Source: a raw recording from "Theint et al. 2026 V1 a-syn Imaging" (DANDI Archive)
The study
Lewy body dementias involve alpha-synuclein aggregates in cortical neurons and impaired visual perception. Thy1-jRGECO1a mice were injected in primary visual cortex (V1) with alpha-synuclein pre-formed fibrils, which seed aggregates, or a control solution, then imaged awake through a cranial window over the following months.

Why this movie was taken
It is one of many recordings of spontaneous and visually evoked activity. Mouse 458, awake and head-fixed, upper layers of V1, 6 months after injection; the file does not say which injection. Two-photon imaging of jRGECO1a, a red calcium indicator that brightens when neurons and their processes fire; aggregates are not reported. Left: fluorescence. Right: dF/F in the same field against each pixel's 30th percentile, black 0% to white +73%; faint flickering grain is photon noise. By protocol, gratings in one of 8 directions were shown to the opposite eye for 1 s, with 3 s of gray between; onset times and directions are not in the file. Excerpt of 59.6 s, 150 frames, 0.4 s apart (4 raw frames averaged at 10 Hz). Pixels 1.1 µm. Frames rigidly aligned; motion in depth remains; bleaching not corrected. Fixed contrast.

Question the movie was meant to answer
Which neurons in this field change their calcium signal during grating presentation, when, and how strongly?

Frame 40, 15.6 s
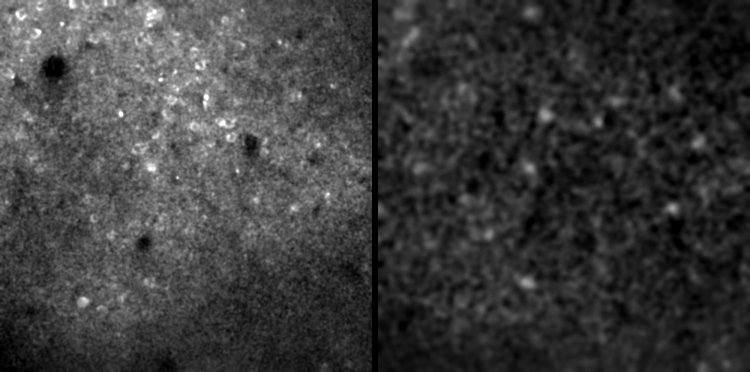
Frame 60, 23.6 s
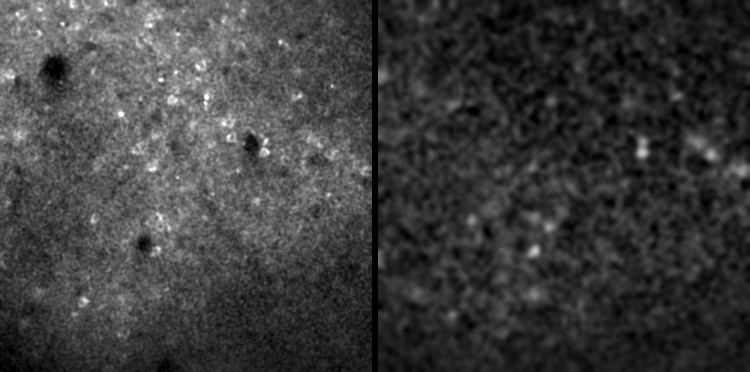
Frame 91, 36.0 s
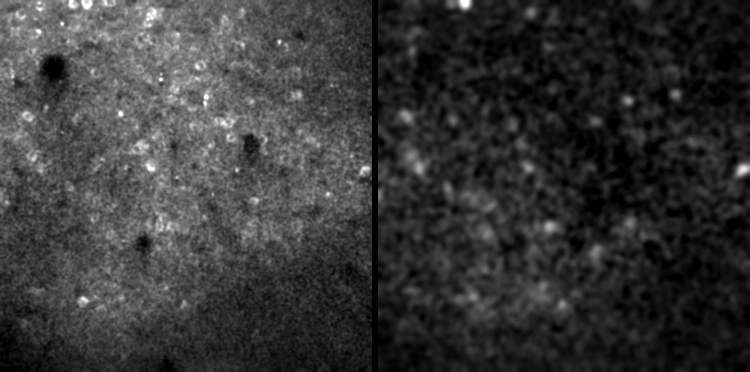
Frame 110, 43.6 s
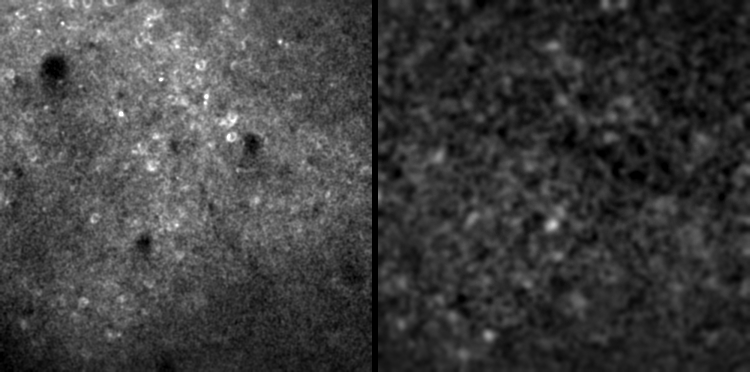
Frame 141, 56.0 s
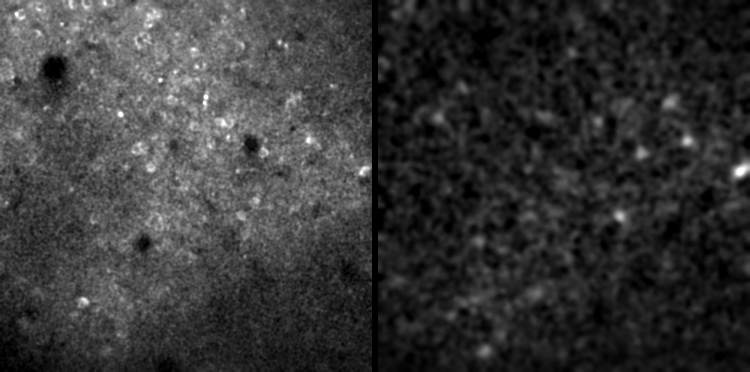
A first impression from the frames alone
The same scattered group of about six neurons lights up together at 30.4 s and again at 38.8 s. Seen: the dF/F maps at 30.4 and 38.8 s share about six bright somata in matching positions across most of the field, while neuropil is only moderately raised. Both frames fall about 0.8 to 1.2 s before the expected neuropil peak. At 34.0 s, one cycle earlier than 38.8 s, the lower pair cell and its left neighbour are again weakly up, but most of the group is not. The notes treat most of these cells singly, so a repeating ensemble is new. Inference: this could be an assembly with shared input that fires during the gray interval or just before the neuropil response, either spontaneous or tied to two presentations about 8 s apart. Repeated co-active ensembles are known in mouse V1. The members are separated by quiet cells, which argues against a local focus change. Two matches in a sampled set of frames could still be chance.

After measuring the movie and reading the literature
Six neurons coincide twice; assembly not established
The same six scattered visual-cortex neurons brighten together in 2 of 150 frames, at 30.4 s and 38.8 s, but they do not tend to fire together in the rest of the minute, and two matches are too few to tell a working group from a chance coincidence.

Missing first: onset times, running and pupil records, raw 10-Hz frames and a second recording of this field were not available. So cause, stimulus phase and repetition across days are untested.

Seen: six of six named neurons exceed z = 4 at 30.4 and 38.8 s, and in no other of 150 frames. They are the same somata, with no shift or visible focus change. The joint onset is loose: two members are already up one frame before each event, and three peak one or two frames later in the first.

Could processing have made it? Averaging four raw frames merges events up to 0.4 s apart, and indicator decay extends them, so 'together' means within about 0.4-1 s; order is lost. The dF/F display cannot create the match, because it survives local background subtraction on the fluorescence panel. The 60-s excerpt limits the number of repeats that could be found.

Inferred: whether this is an assembly. Evidence is split. Against, a best match this good arises in 62-70% of phase-preserving shuffles by correlation and 55% by overlap. Outside the two events the six are uncorrelated (0.003; matched sixes p = 0.64). That test works: it picks out three of five other groups chosen by frame overlap (uncorrected), and would detect two more joint firings 98% of the time, but one more only 8%.

For it, this pair beats shuffles if taken as pre-chosen, and all six coincide twice in 0 of 20,000 phase shuffles, or 0.2% of local shuffles that keep slow activity changes. Those figures are post hoc, since cells were picked for coinciding. More fairly, the movie as a whole recurs more than chance: 4 separate episodes reach this similarity, against 0.4-0.7 expected. Two of the four have gaps near the 80- and 30-frame lags that are raised in the grating movies; this pair does not. With about 0.6 chance episodes expected, one unexplained match is not decisive.

Direction tuning is not indicated. Patterns repeat at 32 s in 3 of 4 grating movies, weakly in the fourth, and in 0 of 2 spontaneous ones; I infer a repeating direction order. One cycle before the second event 1 of 6 cells is up, a single weak test.

My judgement: coincidence about 0.6, assembly about 0.27, tuning about 0.08, artefact or mismatch the rest. Recurring V1 ensembles are already published (PMC8376248), so a true case would add little. The source paper could not be read, the injection is unknown, and nothing here bears on alpha-synuclein.

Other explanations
(a) A genuine spontaneous or state-driven assembly: about 0.27. For: all six twice; movie-wide excess. Against: no coherence outside the two events. That test detects two further joint firings 98% of the time but one further only 8%, so a group that fired only twice is not excluded.
(b) Shared grating tuning: about 0.08. Population patterns repeat at 32 s (lag 80) with excess 0.044-0.049 in 3 of 4 grating movies, 0.009 (p = 0.047) in the fourth, and not in 2 of 2 spontaneous ones (p = 0.96, 0.66). Inferred, not shown: direction order repeats every 8 presentations. One cycle before 98 is frame 18, where 1 of 6 members is up; every other one-cycle partner is outside the clip. The gap of 21 frames is not a cycle multiple. One expected repeat is a weak test.
(c) Motion, focus, display: about 0.03. Shifts normal; frame-to-frame depth motion cannot be measured directly.
(d) Mis-matched somata: about 0.02.
Untested: gray interval versus grating onset. The frames lie 3 and 2 frames before that cycle's neuropil peak (frames 80 and 100); onset times are missing. Running and pupil are not in the file, so state is untested.

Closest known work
Nearest: PMC8376248 (opened, passages): ensembles in L2/3 of awake mouse V1, spontaneous and evoked, that exceed shuffles and can last weeks. Same: scattered co-active V1 neurons by two-photon. Differs: statistical detection over 5-min sessions; here two occurrences. Nothing is left as new beyond one unproven example.
PMC11015011 (opened, passages): ensembles during 8-direction gratings, with stimulus times and at least 6 repeats per direction; here times are unknown.
PMC8643497 (opened, passages): fibril seeding raised pairwise correlation during whisking in S1, not at rest; other area, known treatment.
PMC4338011 (search opening only): V1 ensemble patterns awake and anaesthetised.

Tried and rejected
Per-pixel noise scaling missed often-active cells; replaced by local noise. The upper-right cell was first mislocated at (48,288) and (103,293); it is at (95,298). My first filing said 'not supported' and gave this cell z about 13/14 at 77/98; it is 7.4/14.4. The set-level shuffles went partly against that verdict, so it is now 'cannot tell'. Concern that quiet frames inflated the correlation null was tested and changed little for phase shuffles. At z > 4 rate-corrected overlap ranks only 40th. Among 43 frames shown to the reader, overlap at z > 5 gives P(max) 0.097 with free shifts, 0.34 phase-preserving, 0.21 local. Field matching failed. One comparison crashed and was rerun.

